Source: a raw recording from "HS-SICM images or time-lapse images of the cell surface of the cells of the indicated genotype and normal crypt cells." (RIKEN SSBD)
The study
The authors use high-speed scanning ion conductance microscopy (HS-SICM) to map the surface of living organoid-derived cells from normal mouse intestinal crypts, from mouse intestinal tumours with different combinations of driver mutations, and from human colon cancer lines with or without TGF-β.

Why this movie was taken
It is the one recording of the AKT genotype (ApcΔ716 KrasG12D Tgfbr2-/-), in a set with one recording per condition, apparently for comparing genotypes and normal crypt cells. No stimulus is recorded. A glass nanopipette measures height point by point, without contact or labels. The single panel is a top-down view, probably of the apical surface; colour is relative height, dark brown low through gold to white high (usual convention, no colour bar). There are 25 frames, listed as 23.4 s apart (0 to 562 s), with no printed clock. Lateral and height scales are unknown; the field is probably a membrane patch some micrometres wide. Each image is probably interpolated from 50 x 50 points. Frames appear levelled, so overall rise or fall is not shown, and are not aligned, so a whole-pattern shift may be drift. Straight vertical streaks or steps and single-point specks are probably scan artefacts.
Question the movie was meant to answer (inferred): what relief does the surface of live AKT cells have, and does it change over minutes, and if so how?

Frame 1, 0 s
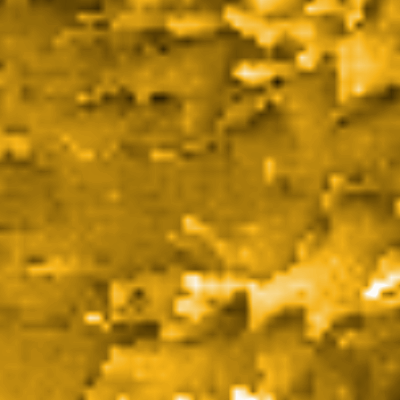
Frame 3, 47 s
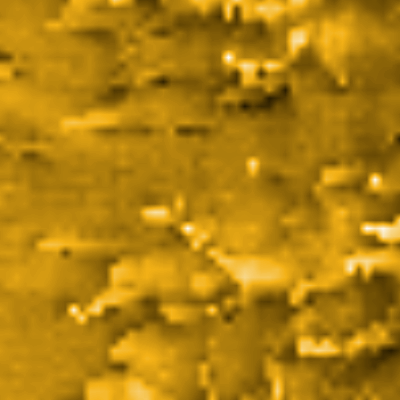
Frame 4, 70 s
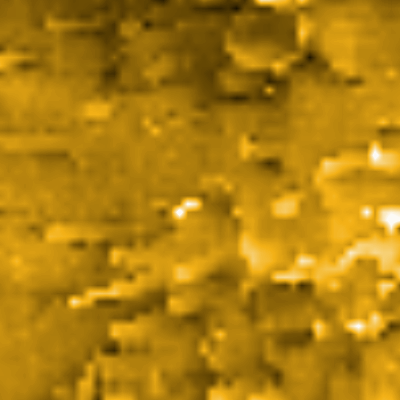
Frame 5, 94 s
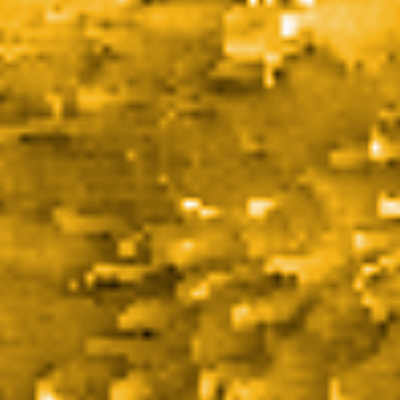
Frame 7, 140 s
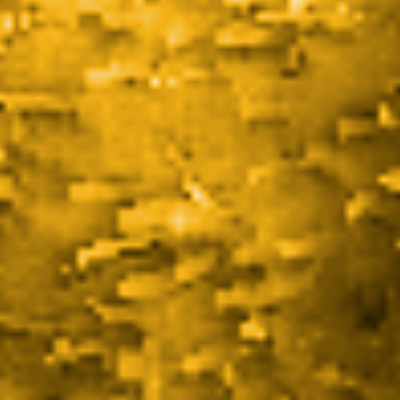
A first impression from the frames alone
One thin bordering ridge appears to outlast nearly all folds, for about five minutes. Frames: a thin line of the same slope is seen next to the plain at 0, 23, 117, 211, 258, 281, 304 and 328 s. By eye, its upper end follows roughly the shared shift, although it sometimes breaks up or is flanked by a second short line. Folds a few scan points away are replaced several times. The notes describe it only early on, and the summary names a different marginal ridge (234-468 s) as the durable one. Inference: this may be a different structure from a ruffle, such as a junctional border, an actin cable or a scaffold-anchored fold. Repeated rebuilding at one site is the alternative.

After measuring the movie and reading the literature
A recurring ridge, not uniquely long-lived
On one live tumour-cell surface, a thin diagonal ridge is found at the same moving place in 14 of 15 images over five and a half minutes, but five or more other places on the same surface keep ridges about as persistently, and the images cannot show whether it is one lasting ridge or several in turn.

Two tests the claim needs could not be run: nothing labels actin or junctions, and images 23 s apart cannot tell one lasting ridge from several built in turn. The test of exceptional durability could be run and did not single this ridge out.

What is seen, at one site in one recording: after correcting for the surface's steady movement, about 1.2 scan points per frame, a diagonal ridge is present within two points of the same place in 14 of 15 frames from 0 to 328 s, or 12 of 15 within one point. None of 300 frame shuffles did as well, there or at the best diagonal site elsewhere. It is raised on both sides.

It is not shown to be one ridge. It is reduced to blobs at 70-94 s, and two roughly parallel lines coexist at 187-234 s, after which the best fit jumps. Tracking does not settle this: its longest unbroken piece is 3-6 frames with strict linking and up to 10 with looser linking, which also joins unrelated ridges in shuffled frames. The local pattern there changes more than usual: at 117 s its correlation is 0.18-0.29, field median 0.42; narrower filters put it near or below the median.

Most ridge detections are brief, so the reader was right that it outlasts most folds. But it is one of seven to nine sites that recur beyond chance, five or six of the others not near-horizontal. Against my reading, it ranks first by excess over chance at the looser tolerance, about third at the stricter. A near-horizontal fold to its left is visible for 18 frames, though it travels sideways about 11 points.

Could processing have made it? Frames are levelled, colour-rendered and interpolated from about 50 x 50 points. This could alter apparent contrast and break up a thin line, but is unlikely to place a diagonal ridge at one moving site. Drift was estimated from the same frames, which favours persistent features everywhere; the shuffle does not remove that bias.

I therefore favour an ordinary fold, or a succession of them, at a plateau margin (about 55%), over one continuous fold (33%), a special structure (9%) or artefact (3%). Mechanism is untested, and the count supports no statement about other cells or genotypes; other movies contain recurrent ridge sites of some kind. The nearest paper opened describes zebrafish microridges that bend, break and reconnect within minutes; what is left as new is only this site's count. The record is silent and the source paper was not found.

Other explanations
(1) One continuous ordinary fold that bends and dips below detection: about 33%. For: 14/15 occupancy; tracks up to 10 frames with looser linking. Against: two lines at frames 9-11, blobs at 4-5; looser linking also makes long chance tracks.
(2) Distinct stable structure (junction border, actin cable, anchored fold): about 9%. For: same place and slope; top site by excess at +/-2 points; borders the plateau in frames 12-15. Against: no continuous border seen, local pattern changes more than usual, 6-8 other sites pass the same test. No label, so not tested.
(3) Scan artefact or chance alignment: about 3%. Against: diagonal, co-moving, 0 of 300 shuffles as high.

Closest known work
Nearest opened: PMC4309568 (passages): zebrafish apical microridges bend, break and reconnect in images every 2 min while organisation remains. Same: ridges remodel within minutes. Differs: squamous epithelium, F-actin label, not a tumour cell or SICM.
PMC7961864 (passages): SICM of live osteoblasts shows dorsal ruffles about 1 x 0.8 um, 100-300 nm high, streaky along the fast scan. Differs: 68 min per image, no lifetimes.
PMC13087940 (review passages): cites fast SICM of microvilli (Ida 2017) and circular dorsal ruffles (Leitao 2021); originals not opened.
PMC9264614, PMC5481797, PMC5902610, PMC8042924: abstracts only, background on ruffles.
Left as new: only the count for this one site in one AKT recording.

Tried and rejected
Averaged kymograph along the line: ambiguous, as the line shifts and doubles. Best ridge per frame against random windows: weak, p 0.02-0.41 in frames 1-15. Bright spot as drift landmark: tracker switched spot at frame 13. Track lifetime as proof of discontinuity: rejected after the linking sensitivity test. Raw occupancy across orientations: horizontal ridges have high baseline (0.43), so a shuffled null at the same site and orientation is used. Perpendicular positions of -0.9 to +2.4 points were picked by hand from a check and are only a guide.

